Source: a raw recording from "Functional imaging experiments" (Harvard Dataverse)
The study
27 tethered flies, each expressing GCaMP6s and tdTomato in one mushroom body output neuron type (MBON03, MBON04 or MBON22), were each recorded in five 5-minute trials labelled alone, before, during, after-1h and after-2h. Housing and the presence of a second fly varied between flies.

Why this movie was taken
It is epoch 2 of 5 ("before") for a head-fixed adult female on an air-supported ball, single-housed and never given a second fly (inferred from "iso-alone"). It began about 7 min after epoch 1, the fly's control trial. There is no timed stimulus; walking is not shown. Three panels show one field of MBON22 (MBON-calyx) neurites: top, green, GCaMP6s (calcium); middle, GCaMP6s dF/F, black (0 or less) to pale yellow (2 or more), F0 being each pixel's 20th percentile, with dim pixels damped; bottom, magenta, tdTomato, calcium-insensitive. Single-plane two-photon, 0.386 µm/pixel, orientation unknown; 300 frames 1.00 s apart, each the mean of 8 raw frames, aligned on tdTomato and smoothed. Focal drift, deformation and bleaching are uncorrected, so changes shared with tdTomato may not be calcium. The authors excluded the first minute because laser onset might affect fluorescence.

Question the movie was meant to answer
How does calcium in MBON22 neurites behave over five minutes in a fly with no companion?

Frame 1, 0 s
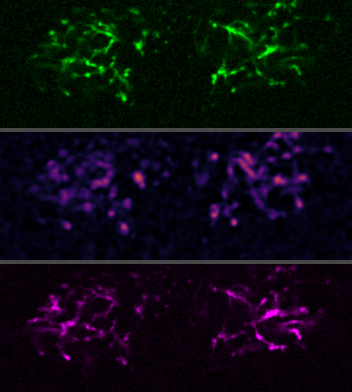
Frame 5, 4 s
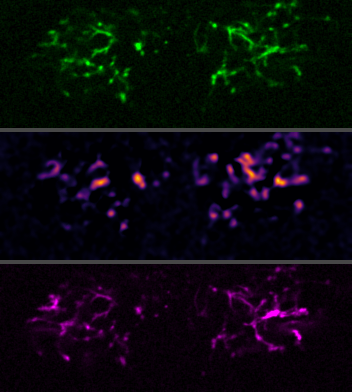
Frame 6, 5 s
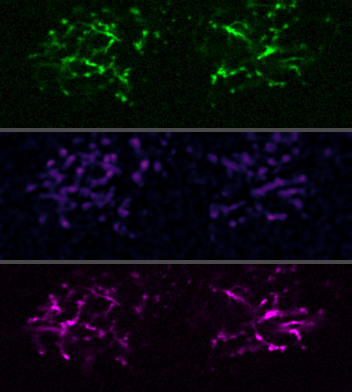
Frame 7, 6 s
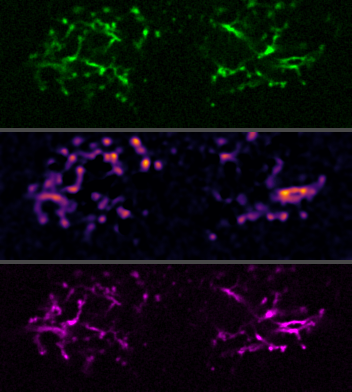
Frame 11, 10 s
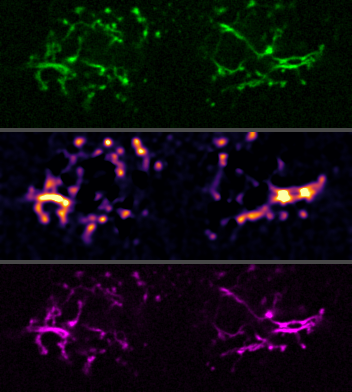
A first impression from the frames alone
Two neurite classes on each side: low-ratio lateral branches that swing in calcium, and high-ratio medial branches that do not. Lateral branches repeatedly gain and lose GCaMP6s while their tdTomato changes little (71-77, 107-113, 146-152, 273 s). Oblique, medial and peripheral neurites change GCaMP6s only in step with tdTomato. The notes put the medial GCaMP6s/tdTomato ratio at about three times the lateral one, even at lateral peaks, and report the same division in this fly's first and third recordings. One MBON22 per hemisphere does not obviously predict this. Possible causes (inference): a second neuron labelled by the driver, neurites with chronically high or saturating calcium, or real dendrite/axon or branch compartments. If it is a second cell, whole-field averages called MBON22 would mix an active and a steady cell, which bears directly on the study's measurements.

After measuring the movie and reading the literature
Steady and fluctuating neurites mixed in one recording
In all five recordings of one fly labelled for a single brain neuron type, the glowing branches fall into two sets on both sides of the image: one whose calcium signal rises and falls together on the two sides, and a greener set that stays nearly flat, so the recordings may mix two kinds of cell, although no branch was traced to a cell.

The claim needs three tests that could not be run: tracing to cell bodies, single-cell labelling, and other MBON22 flies. What follows is one fly, five of five epochs.

The movie was meant to show MBON22 calcium in a fly without a companion, but the labelled neurites behave as two populations. The GCaMP6s/tdTomato ratio has two modes 4.15-fold apart, with 6% of pixels between; pixels matched for tdTomato brightness still split. Low-ratio pixels are lateral in both arbors, high-ratio pixels medial and peripheral.

Lateral branches swing 2.2-fold in ratio, and fast variation is about ten times the medial one, with a medial-on-lateral slope of 0.006. Adding 5% of the lateral signal to the medial trace would have been noticed in this movie (r 0.49 against 0.06), though not reliably in epochs 4 and 5. Time courses from the opposite side recover the ratio classes, with or without intermediate pixels.

Lateral branches of the two sides move in lockstep (r 0.989-0.997, 5 of 5 epochs), also with separate backgrounds. One-second averaging hides faster lags. Lockstep fits a bilaterally projecting cell, as described for MBON22 terminals (PMC4273437), or strong shared drive. The classes mirror each other across the midline, which argues against left and right MBON22 as the two sets.

Several measurements go the other way. The medial ratio shares a small fluctuation between sides. Slow trends correlate about 0.5 with lateral in epochs 4 and 5 and about -0.5 in epoch 1. Lateral ratio correlates with tdTomato in epochs 1-3, so some focus or bleed-through contributes; and only 28-42% of intermediate pixels lie near both classes. Bleed-through cannot be rejected for the left side of epoch 3.

Rigid alignment, frame averaging and smoothing could blur borders and hide fast events, but are not expected to create a ratio split that repeats in both halves of every movie. A single plane cannot show where branches join.

A second labelled cell type is the best explanation (about 70%, inferred); compartments of one cell (15%) and left/right homologues (10%) remain. Off-target labelling is a known hazard of such drivers, so what is new is this instance.

A mask over all neurites would swing 0.25 log units in green where lateral branches swing 0.79, since 67% of the light is medial. Whether the authors' masks mixed the sets is unknown: the record is silent and the paper was not found.

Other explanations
(a) Compartments of one MBON22, about 15%. For: one cell type was intended; slow trends correlate in epochs 4-5. Against: almost no fast coupling, 3.4-4.2-fold ratio difference; it needs chronically high calcium beside freely swinging branches. The medial first-minute rise may be headroom or laser photophysics, so saturation is not settled.
(b) The two sets are left and right MBON22, each bilateral, one unhealthy or differently expressing, about 10%. For: explains lockstep and a flat bright set. Against: mirror-image homologues should swap territories across the midline, yet crossed overlap is near zero or negative in 5 of 5 epochs. Survives if the arbors are anatomically unusual.
(c) Focus, motion, scaling, clipping, bleed-through, smoothing or shared background, under 5%. Against: focus index r 0.03-0.18, separate backgrounds leave the result unchanged, clipping 0.4-1.5%. For a contribution: lateral ratio correlates with tdTomato in epochs 1-3, and left green-to-red slopes reach 0.56 raw (epoch 1) and 0.31 partial (epoch 3) against medial R/G 0.47 and 0.36.
(d) Whether the medial set is silent or has chronic high calcium cannot be told here.

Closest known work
Nearest, PMC4273437 (opened, passages): one MBON-calyx per hemisphere, in MB622B and MB242A; dendrites in calyx, pedunculus and lateral horn, terminals bilateral in the crepine; off-target cells vary with reporter insertion. Same: bilateral projection, driver caveat. Differs: anatomy only, no calcium, and no second cell named for MB622B in the passages read.
PMC4273436 (opened): MB622B expresses in MBON-calyx; no recordings of it in the passages read.
PMC7909955 (opened): MBON22 is listed; nothing on its activity in the passages read.
PMC10945696 and PMC11778931 (opened): no match for MBON22.
PMC7582864 (opened): social experience and Kenyon cells.
PMC7541083 (abstract only): spatially localised activity in the APL neuron, a precedent for compartments; different cell, local stimulation.
Left as new: the measured two-class calcium and ratio split in one fly's MBON22 recordings.

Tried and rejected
Focus or shape change as driver (r 0.03-0.18). Shared background as the source of lockstep (separate backgrounds: r 0.989-0.997). Mask threshold and exclusion of intermediate pixels (AUC 0.976-1.000). Class assignment unstable in time (100% agreement between halves). Brightness as cause of the split. Circularity (opposite-side time courses recover classes). Left v right homologues (mirror test; unlikely, not excluded). Medial tdTomato as bleed-through: partial slope 0.12-0.18 in 9 of 10 side-epochs v medial R/G 0.34-0.47; epoch 3 left is 0.31 v 0.36, so not rejected there.

